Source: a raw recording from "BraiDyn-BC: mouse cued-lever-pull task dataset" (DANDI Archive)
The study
Water-restricted, head-fixed mice learned over 15 sessions to pull a lever with the right forelimb within 1 s of a tone and hold it for water, while the dorsal cortex was imaged. The collection (25 mice) was made to relate cortex-wide activity to movement and learning; mice were also imaged at rest and, under anaesthesia, during sensory stimulation.

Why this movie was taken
One of many, not chosen for its content. Awake male VGluT1-Cre::Ai162 mouse, training day 12. Excitatory neurons express GCaMP6s, seen through intact skull as population signal, not single cells. Left: blue-excited fluorescence, fixed contrast. Right: blue minus violet dF/F, reducing blood-flow signals (some remain on vessels); brighter = more active, -4.5 to +27.4% against each pixel's 25th percentile in the clip. Olfactory bulbs top, visual cortex bottom, left hemisphere left. 0-59.4 s, 199 frames about 0.3 s apart, each averaging 9 raw frames, blurring faster events. Scale not recorded. Tones (0.2 s): 3.8, 19.5, 26.9, 56.1 s (successful pulls; water 4.1, 19.9, 27.3, 56.4 s); 42.8, 51.9 s (pull too short); 47.2 s (missed). Other pulls occur between tones, the longest about 31-39 s.

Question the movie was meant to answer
Does cortical activity change around tones, pulls, licks and water, where and when, and does it differ between trial outcomes or untriggered pulls?

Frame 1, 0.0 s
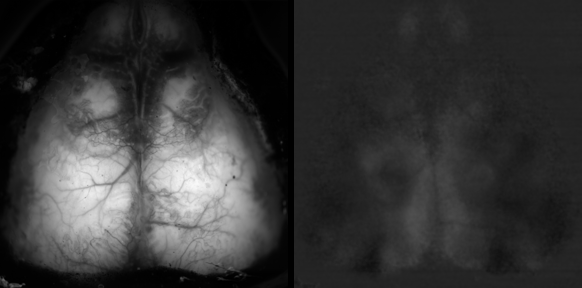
The dorsal cortex of an awake, water-restricted mouse lies here under intact skull, with the olfactory bulbs at the front, motor areas behind them, somatosensory cortex to the sides, and retrosplenial and visual cortex at the back. Its VGluT1-expressing excitatory neurons carry GCaMP6s, which brightens when spiking and synaptic input raise calcium, so each pixel sums many cell bodies, dendrites and axons. The raw fluorescence shows where labelled tissue can be seen through bone and vessels, and is not a map of activity; the corrected dF/F is the activity readout.

In a trained mouse, the tone should reach auditory areas, motor cortex and its subcortical partners should drive the right forelimb, and touch and proprioception from the limb should return mainly to left somatosensory cortex. Licking and reward would then recruit orofacial and wider networks. The experiment asks which of these stages appear, and whether they depend on outcome.

Now, 3.8 s before the first tone, the cortex is near its low baseline. Retrosplenial cortex is modestly more active in a band on both sides of the midline, with fainter patches in left parietal-somatosensory cortex and the olfactory bulbs. This is probably spontaneous activity, since no tone has yet sounded, though an unreported movement could contribute.

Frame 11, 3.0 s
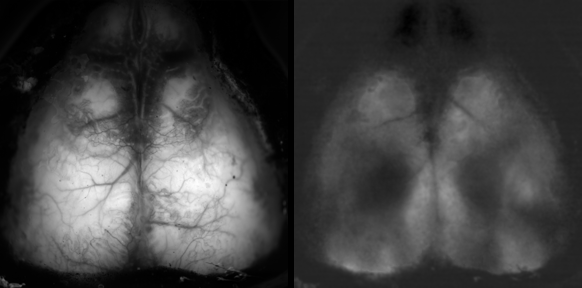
Before any tone, excitatory populations in both hemispheres pass through two distinct patterns. By 0.6 s, paired medial somatosensory patches, probably hindlimb or trunk cortex, are active together with visual cortex; visual activity strengthens at 0.9 s, more on the left, and both are nearly gone by 1.5 s. Anterior motor cortex then rises on both sides, joined by lateral somatosensory cortex, probably its face region, by 2.1-2.4 s. Retrosplenial cortex follows from 2.4 s, and by 3.0 s activity is broad, with visual cortex active again but the earlier medial somatosensory patches low.

The tone is still 0.8 s away, so it cannot be the cause. The lever and lick sensors register nothing yet and body movement is below its session average, so a pull, drinking or a large postural shift is unlikely. Anticipation, whisking or small facial movements remain possible, as does internally generated activity. The bilateral pattern argues against right-forelimb feedback alone. Blood-flow residue probably contributes to the dark vessel lines, but not to these regional shifts in sequence. The upcoming trial therefore starts from an already active cortex.

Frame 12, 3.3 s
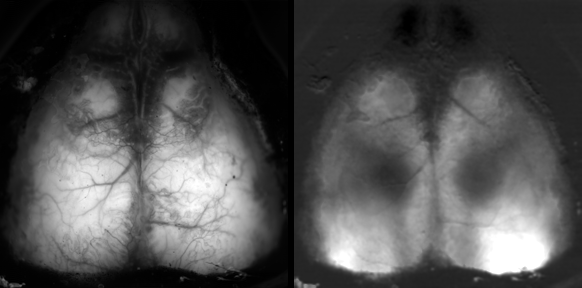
Visual cortex surges on both sides, more strongly in the right hemisphere. Within about 0.3 s, right visual cortex goes from about 6% to the top of the display range and the left from about 7% to 21%, while a weaker rise extends forward toward parietal cortex. The left side is brightest at its posterolateral edge. GCaMP6s rises within a few hundred milliseconds and decays more slowly, so a jump this fast suggests many excitatory neurons firing nearly together.

The tone is still about 0.5 s away, so this is not a tone response. Visual input reaching mainly the left eye could favour the right side. An eye movement is another candidate: in other mice, saccades excite primary visual cortex even with both retinas silenced, through the pulvinar [PMC9534749]. Arousal could raise visual gain too, but recorded body movement is low. New relief-like edges on tissue outside the cortex suggest a slight head shift; it could change this signal by only a percent or two, far less than the rise seen.

Motor and retrosplenial cortex brighten only modestly, and the medial somatosensory patches stay comparatively low, so the surge is regionally selective.

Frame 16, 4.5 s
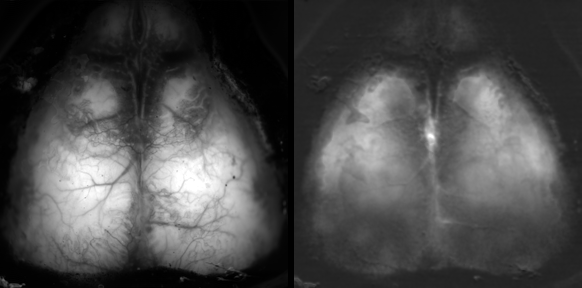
Activity shifts from visual to frontal and somatosensory cortex as the mouse makes its rewarded pull and drinks. The visual surge has mostly faded by 3.9 s, quick for GCaMP6s, so the event was brief, though blood-flow residue may have sharpened the fall. Head shift was too small to have produced it.

No distinct tone response is visible at 3.9 s, although auditory cortex lies at the poorly seen lateral edge. Anterolateral motor cortex was already about 11% above baseline before the tone. By 4.2 s, after pull onset at 4.0 s and water at 4.1 s and as licking begins, it rises to about 17% on both sides. By 4.5 s lateral somatosensory cortex, probably face and forelimb, is strong, and the previously low medial patches have filled in, while visual and retrosplenial cortex are lower. The near-symmetry suggests licking and orofacial feedback joined to the right-forelimb pull, but the two overlap too closely to separate.

The intense midline streak follows the sagittal sinus and its veins and starts with the licking, so it is probably a blood-volume change, not neurons. In mice expressing activity-independent GFP, movement also brightens tissue through vasoconstriction, and the sinus contributes strongly [PMC12119086].

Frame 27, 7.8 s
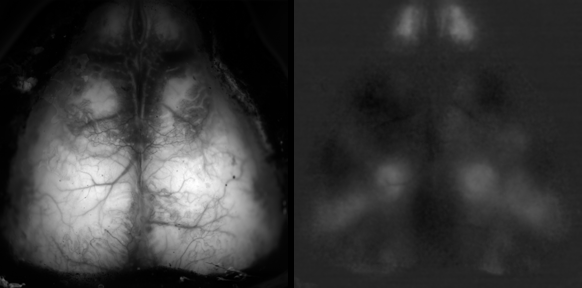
After the reward, activity leaves frontal motor cortex and settles in more posterior somatosensory territory on both sides. Anterolateral motor cortex is largely quiet by 6.0 s, while lateral somatosensory cortex fades more slowly. The medial patches, probably hindlimb or trunk cortex, stay active, joined by a band running posterolaterally, perhaps posterior barrel field and adjoining parietal cortex, which is strong at 6.6-7.2 s. Two further brief pulls are recorded at 6.2 and 7.0 s, and the patches rebound at 6.3 and 7.2 s, so repeated limb and postural feedback probably helps sustain them. Whisking could add to this, but whiskers are not recorded.

The olfactory bulbs rise by 5.1 s, peak near 7.2 s and remain active at 7.8 s. Lick contacts ended at 4.7 s, so this peak is too late to be tied to drinking alone. VGluT1-positive mitral and tufted cells may be driven by faster sniffing as the mouse moves, though residual blood flow could contribute.

By 7.8 s, motor and lateral somatosensory patches are the darkest cortex, perhaps from reduced firing or imperfect blood-flow correction. The midline streak is nearly gone by 5.4 s, soon after licking stops.

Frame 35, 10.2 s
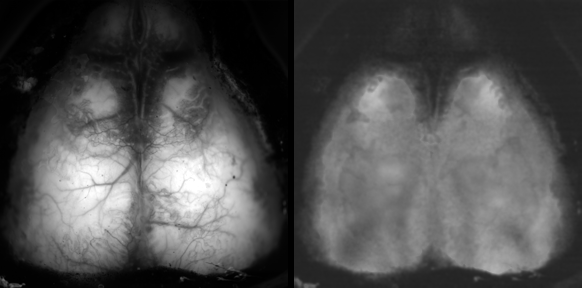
The cortex goes quiet after the trial, then swings into a near-global active state with no tone to trigger it. The medial somatosensory patches and olfactory bulbs fade by 8.7 s, while visual cortex dips on both sides at 8.1 s and again at 9.0 s, probably as spontaneous fluctuation.

Reactivation starts unevenly. At 9.3 s a right visual patch and faint retrosplenial and frontal activity appear. By 9.9 s motor, retrosplenial and visual cortex are active together, while right medial somatosensory cortex lags. By 10.2 s that gap has filled, anterolateral motor cortex is among the strongest areas at about 16%, and the left medial somatosensory patch stands out.

This state coincides with an untriggered pull recorded at 9.9-10.3 s, without a lick contact. Motor cortex therefore reaches nearly the level of the rewarded pull, again on both sides, so neither tone, water nor detected licking is needed for the bilateral activation. Neuromodulation and thalamic input accompanying the movement can excite much of the cortex together. The faint activity at 9.3 s precedes the pull and could be preparation or chance. The olfactory bulbs stay low, which argues against a uniform illumination change.

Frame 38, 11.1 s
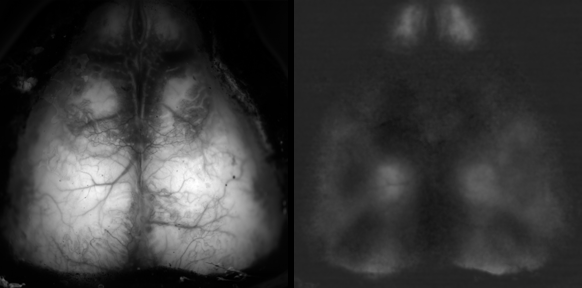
The near-global active state collapses within about 0.9 s as the untriggered pull ends at 10.3 s, leaving excitatory populations active mainly in the paired medial somatosensory patches and the olfactory bulbs. Frontal motor, retrosplenial and visual cortex are already falling at 10.5 s, just as the medial patches peak, more strongly on the left. Lateral somatosensory cortex fades more slowly, through 10.8 s. By 11.1 s frontal cortex is near baseline, and only the posterior visual margins stay modestly active.

If the patches are hindlimb or trunk cortex, touch and proprioception from a postural adjustment during and after the pull, perhaps greater on the right side of the body, would explain them, though posture was not filmed. Such a fast fall suggests synchronous firing stopped abruptly, though imperfect blood-flow correction could deepen it.

The olfactory bulbs rise from 10.5 s as cortex falls, so they follow the cortical event with a delay instead of sharing its time course. This order resembles the one after reward, but no water was delivered here, which further weakens a link between bulb activity and drinking; sniffing or breathing changes with movement are likelier.

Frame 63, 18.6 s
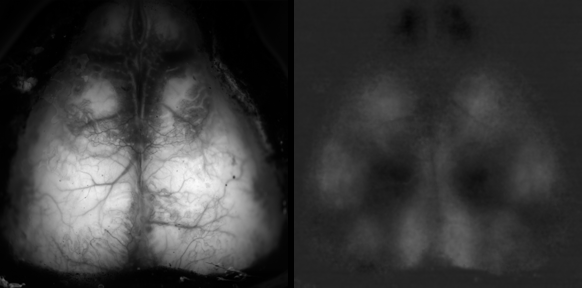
Without tone or water, the cortex moves through several regional states, two of them with brief untriggered pulls. By 12.3-12.6 s nearly the whole cortex is below baseline, deepest in medial frontal, retrosplenial and visual areas. At 13.5 s anterolateral motor cortex is strongly active on both sides, with weaker lateral somatosensory activity, just after a pull at 13.4 s and without a lick contact. By 15.0 s it is quiet again, while right visual cortex surges; the repeated right bias favours left-eye input or an eye movement.

Another brief pull at 15.4 s is accompanied by broad activity at 15.6 s, including lateral somatosensory cortex and the medial patches, more on the right. By 16.2 s only weak patches and still-active olfactory bulbs remain. At 17.4 s retrosplenial and medial frontal cortex, stronger on the right, dominate while the patches and visual cortex are depressed. Body movement is then very low, and the pattern resembles the midline network described in resting rodents, so internally generated activity is plausible.

By 18.6 s anterolateral motor, lateral somatosensory and retrosplenial cortex are moderately active and the bulbs are below baseline. The tone, 0.9 s away, may meet an already engaged motor cortex.

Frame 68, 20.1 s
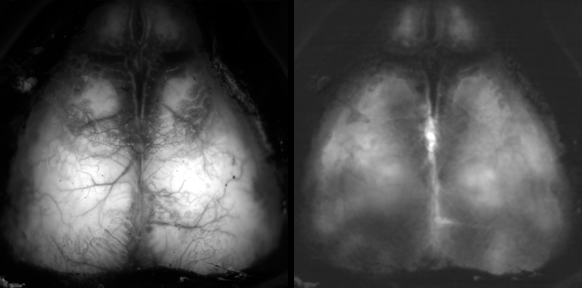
The second rewarded pull recruits motor and somatosensory cortex on both sides, after frontal activity had fallen just before the tone. At 18.9 s excitatory activity spreads across most of the cortex and fills the depressed medial somatosensory patches. By 19.2 s frontal cortex is falling, while the patches, left somatosensory cortex and olfactory bulbs become active. At 19.5 s frontal cortex is near baseline, so my expectation that the tone would meet an engaged motor cortex was wrong.

No discrete tone response stands out; the visual patches at 19.5 s, stronger on the right, began building before it. By 19.8-20.1 s, after the pull and lick contacts both begin at 19.7 s, anterolateral motor and lateral somatosensory cortex rise and the medial patches intensify, while retrosplenial cortex stays lower. This repeats the first success and probably combines pull, licking and body feedback, with no clear left-hemisphere dominance.

The bulbs rise before water, following the earlier broad activity, which favours sniffing or breathing over drinking. The midline vessel streak also returns at 19.8 s, with the onset of pulling and licking, supporting a movement-linked blood-volume change.

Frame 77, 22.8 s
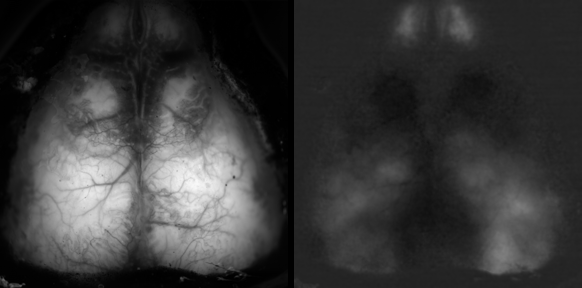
The rewarded pull again gives way to a front-to-back succession of cortical activity, much like that after the first reward. Anterolateral motor and lateral somatosensory cortex peak on both sides around 20.4 s, about 0.5 s after water, while pulling and licking are both in progress; both end near 21.2 s. By 21.0 s the left medial somatosensory patch is strongest, and the patches crest around 21.3-21.6 s, about 1 s after motor cortex. If they are hindlimb or trunk cortex, postural feedback, here greater from the right body, would fit better than forelimb input, but their identity is uncertain.

By 21.6-21.9 s the band running posterolaterally from the patches is active, perhaps barrel and parietal cortex engaged by whisking, and the posterior visual margins rise as frontal cortex fades. By 22.8 s frontal and retrosplenial cortex are below baseline, with activity lingering mainly in right posterolateral and visual cortex.

The repeat across two successes suggests a common post-pull sequence, although the similar untriggered ending near 11 s means reward may not be required. The olfactory bulbs peak near 21.9 s, shortly after the medial patches, and stay active as cortex falls.

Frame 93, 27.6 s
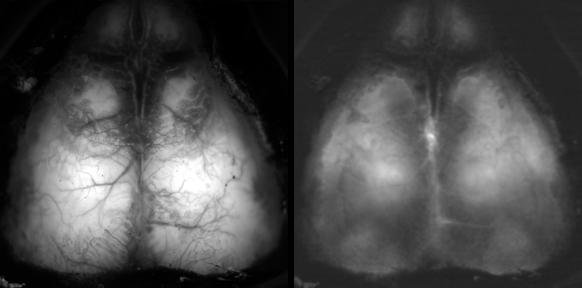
The third rewarded pull again recruits motor and somatosensory cortex on both sides, from a fairly quiet start. After the previous trial and a brief untriggered pull at 23.0-23.2 s, visual cortex surges almost symmetrically at 23.7 s and is still active at 24.3 s, while somatosensory cortex sinks to or below baseline. This symmetry means left-eye input cannot explain every visual surge; arousal or eye movement remains possible.

By 25.2 s the medial somatosensory patches and a frontal band are modestly active, more on the right. Just before the tone, at 26.7 s, medial frontal cortex is low but both patches persist, perhaps reflecting posture or preparation. Motor cortex has not changed by 27.0 s, within 0.4 s of the tone.

After the pull begins at 27.1 s, all these areas climb from 27.3 s. At 27.6 s, 0.3 s after water, anterolateral motor, lateral somatosensory and medial somatosensory cortex are strong, with the left patch brightest, while medial frontal and retrosplenial cortex lag. Tone, pull and early licking cannot be fully separated here. The olfactory bulbs recover from below baseline, and the midline vessel streak returns for a third success at 27.3 s, when licking starts.

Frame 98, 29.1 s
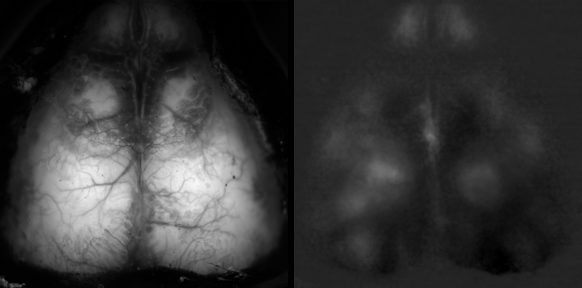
Activity drains from motor cortex and lingers in medial somatosensory territory, in the same order as in the first two successes, but here while the lever is still pulled, until 29.7 s. Anterolateral motor and lateral somatosensory cortex stay strong at 27.9 s, then fall on both sides from 28.2 s, after lick contacts end at 27.8 s. By 28.5 s the medial patches and the band running posterolaterally from them stand out. Motor activity in this signal therefore marks starting the pull, licking, or both, more than holding; continuing posture and whisking feedback would fit the remaining pattern. Visual cortex is near baseline by 28.5 s, and its right side falls below by 28.8 s, whereas its posterior margins rose after the second reward, so visual engagement is not a fixed part of the sequence.

By 29.1 s weak activity remains mainly in the left patch, its posterolateral band and a left visual spot, while the right patch is fainter and right visual cortex is depressed. This left bias could reflect lingering right-body feedback, but the visual spot suggests a broader hemispheric difference.

The olfactory bulbs again outlast the cortex. The midline streak dims but persists, consistent with slow blood-volume change.

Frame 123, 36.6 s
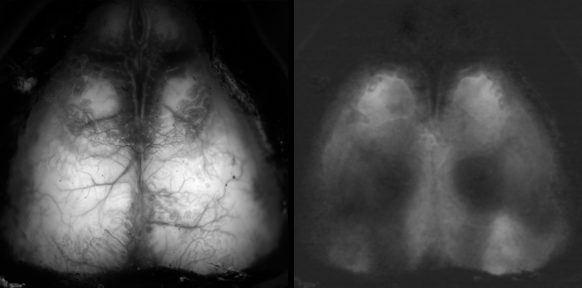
Excitatory activity cycles through several cortical states during the long untriggered pulling, recorded at 31.4-33.3, 33.8-36.9 and 37.4-39.0 s, rather than repeating the rewarded-pull pattern once. The medial somatosensory patches are already strong on both sides at 30.3 s, between pulls, perhaps from postural adjustment. Near pull onset, at 31.5 s, visual cortex surges, mainly on the right (about 21% against 5%), while motor cortex stays at baseline and lateral somatosensory cortex is below it. Head shift is far too slight to explain this surge.

Activity is broad by 33.0 s, when a lick contact occurs, and motor cortex reaches about 10% by 33.3-33.6 s, around the release. The patches, posterolateral cortex and olfactory bulbs stand out at 34.2 s, yet nearly the whole cortex is below baseline at 35.4 s, well within the second pull. By 36.6 s anterolateral motor, retrosplenial and right visual cortex have rebounded, just before the next release, while the patches and bulbs stay low. Sustained pulling therefore does not require sustained elevation of motor cortex; changes of grip, posture, licking or arousal probably drive the swings.

The midline streak is absent near pull onset, and in the trough it stands out only against depressed cortex.

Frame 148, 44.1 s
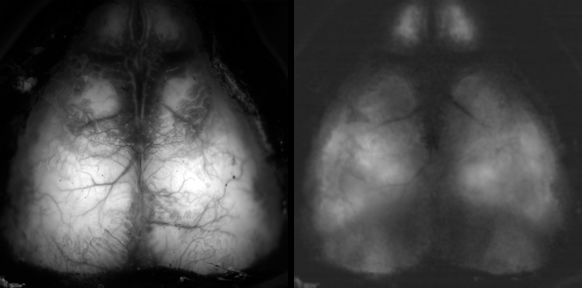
The short, unrewarded pull leaves the cortex in a somatosensory-dominated state much like that after the successes, so water is not needed to produce it. At 44.1 s, 1.3 s after the tone, the medial patches, lateral somatosensory cortex and their posterolateral bands are active on both sides, motor cortex is only moderate, and the olfactory bulbs are strong. Limb, whisker and postural feedback with sniffing would fit.

The preceding state differed. Broad activity near the end of pulling, at 38.7-39.0 s, gave way to a trough at 40.2 s, deepest in visual cortex. At 41.1-41.4 s one of the clip's strongest surges followed, across visual, medial frontal and retrosplenial cortex on both sides (about 26% in right visual cortex), with no tone, lever pull or lick contact recorded. By 41.7 s mainly posterolateral and visual cortex remained.

Motor cortex was near baseline (about 1%) until the tone at 42.8 s and jumped to about 10% by 42.9 s, while the medial patches were still low. The pull also began at 42.8 s, too close to the tone for an ordinary reaction, so it may have been self-timed. Brief lick contacts at 43.0-43.2 s may add to the pattern.

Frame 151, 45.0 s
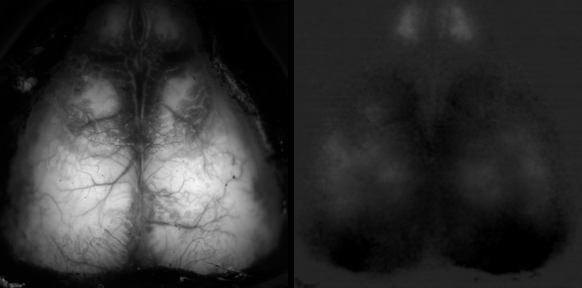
Excitatory activity collapses across both hemispheres after the short, unrewarded pull, again leaving somatosensory cortex and the olfactory bulbs as the last active regions. Motor, somatosensory and retrosplenial cortex already dim at 44.4 s, while left visual cortex holds on. Visual cortex then drops sharply, and by 45.0 s it is the most depressed area, over a larger extent on the right. Only weak activity remains in the medial patches and lateral somatosensory cortex, and the bulbs are fading more slowly.

This fast, bilateral fall suggests a shared loss of drive, probably as movement and arousal subside: recorded body movement drops from well above its session average to below it. The visual trough could reflect reduced arousal-related gain, though delayed blood-flow residue may deepen it; below baseline does not mean silent.

Activity lasted longer after the first two rewards, when the pulls were also longer (1.5-1.7 s against 0.7 s) and, in the first trial, were followed by further brief pulls. The third had faded to weak left-sided activity by 2.2 s after its tone even while the lever was still pulled, so neither this quick ending nor pull duration distinguishes failure from success.

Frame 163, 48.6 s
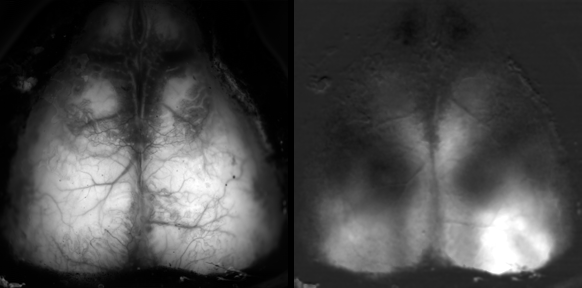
The cortex answers the missed tone with a midline and visual state instead of the motor-somatosensory state seen around pulls. After a near-global trough at 45.6 s, visual cortex rebounds at 46.2 s, mainly on the left, and retrosplenial cortex leads a broad, moderate rise at 46.8 s. By 47.4 s, 0.2 s after the tone, medial frontal cortex is low, while the right medial somatosensory patch and olfactory bulbs are modestly active.

Retrosplenial and medial frontal cortex then rise together by 48.0 s and strengthen by 48.6 s, when right visual cortex surges. Lateral and medial somatosensory cortex stay depressed and anterolateral motor cortex rises only weakly. The tone alone therefore did not evoke the pull-like pattern, which supports movement, licking and body feedback as its source. Disengagement could explain the miss, but similar midline and right-visual states arose without a tone. Renewed edge relief suggests slight head movement, so the mouse was probably not motionless.

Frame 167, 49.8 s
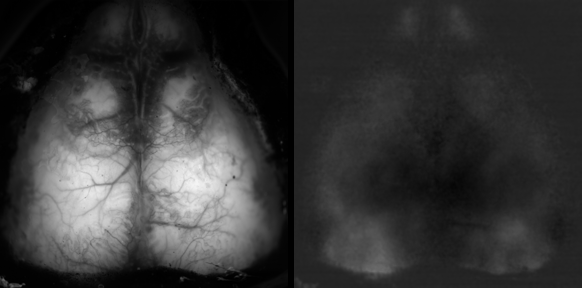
The midline-visual state that followed the missed tone dissolves in about 1.2 s, without the medial somatosensory tail seen after pulls. Right visual cortex falls first, while retrosplenial and medial frontal cortex hold through 48.9 s. By 49.2 s lateral and medial somatosensory cortex have filled in as the midline falls, so activity is briefly moderate and nearly even across both hemispheres. Everything then fades together, and by 49.8 s retrosplenial and medial somatosensory-parietal cortex are below baseline, leaving weak visual activity on both sides.

The brief evening-out is probably one network disengaging while another weakly engages, perhaps with a small movement or arousal change, though no pull or lick contact is recorded and slow GCaMP6s decay blurs the handover. Ending without strong somatosensory patches fits the idea that body feedback sustains them after pulls.

The olfactory bulbs rise only weakly, from below baseline to about 2% by 49.5 s, just after the broad moment in cortex; this again looks like a delayed follower, probably breathing-linked. Right visual cortex stays strong at 48.9 s, and the remaining head shift is far too small to explain its signal.

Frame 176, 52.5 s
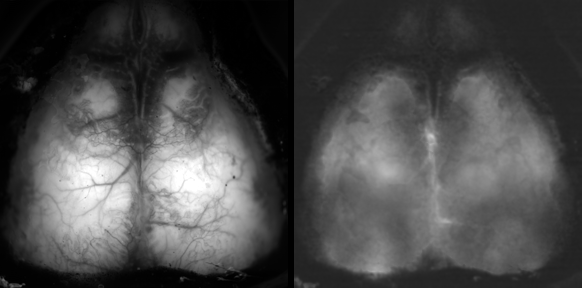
Motor cortex is already active when the tone for the second short pull arrives at 51.9 s. Anterolateral motor cortex rises strongly on both sides at 50.4 s while the medial somatosensory patches fall well below baseline. Right visual cortex surges at 50.7 s, and a weaker retrosplenial and medial frontal band outlasts it. Motor cortex rises again to about 14% by 51.6 s, still before the tone. No pull or lick contact is recorded in these seconds and body movement is very low, so anticipation or suppressed movement is plausible, though licking that missed the sensor or small facial movement could also contribute.

By 52.2 s, as the pull begins, activity is broad, and by 52.5 s lateral somatosensory cortex and the left medial patch stand out, so the body-feedback pattern again appears without water. The left bias fits right-sided body feedback. Slow GCaMP6s decay from the earlier activity blurs any tone response.

Motor cortex was similarly engaged before the first success, but quiet before the first short pull, so engagement before the tone does not track outcome so far. The midline vessel streak returns with this failed pull and its lick contact, so reward is not required for it.

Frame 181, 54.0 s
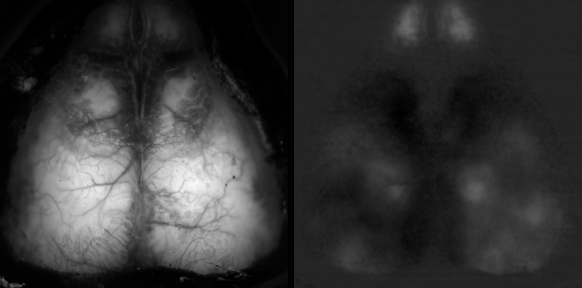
The second short pull runs through the same closing sequence as the successes, although it lasted only 0.2 s and ended at 52.4 s: frontal motor cortex disengages while medial somatosensory cortex and the olfactory bulbs stay active. Motor and somatosensory cortex are strong on both sides at 52.8 s. By 53.1 s frontal cortex is fading while the medial patches stand out, and by 54.0 s it is below baseline, leaving weak activity in the patches, right posterolateral cortex and visual margins.

The left patch leads through 53.1 s, but the right dominates by 53.7 s as the active focus drifts slightly backward on both sides. Feedback may be passing from limb to trunk or to the left body during postural recovery, so the earlier left bias is not a steady signature of the right-forelimb pull.

Visual cortex avoids the deep trough of the first short pull, so that trough does not mark failure. The bulbs strengthen after the patches and without water, again suggesting sniffing that accompanies movement. The midline streak fades within 0.3 s once the pull and its lick contact end, so this vessel signal can be brief.

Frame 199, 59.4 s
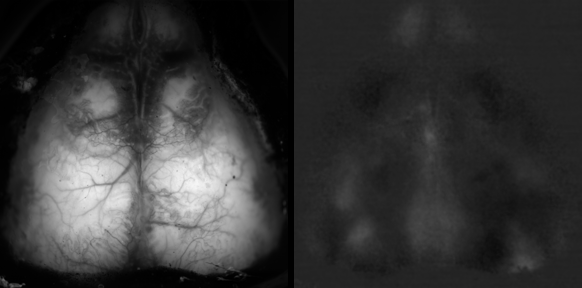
The fourth rewarded pull again drives motor and somatosensory cortex on both sides, and the closing sequence repeats while the lever is still pulled. At 54.6 s visual cortex surges almost symmetrically, to about 20% on each side, with a retrosplenial and medial frontal band, while lateral somatosensory cortex is near baseline and the bulbs are falling; the surge is already fading by 54.9 s. By 55.5-55.8 s, anterolateral motor cortex is active without a recorded pull or lick contact and left visual cortex is depressed, still 0.3 s before the tone. Motor engagement before the tone therefore precedes this success, as it did the first and the second short pull, so it does not predict outcome.

At 56.7 s, 0.3 s after water and during licking, motor and lateral somatosensory cortex are strong, probably from pull, licking and orofacial feedback. By 57.6 s motor cortex fades while the medial patches stand out; by 58.5 s only weak patches and active bulbs remain, although the lever is held to the end. Motor activity here again marks pull initiation or licking more than holding. At 59.4 s weak retrosplenial activity and scattered posterior spots replace them, perhaps a return to internally driven activity.

The midline streak fades over seconds, favouring blood-volume change.

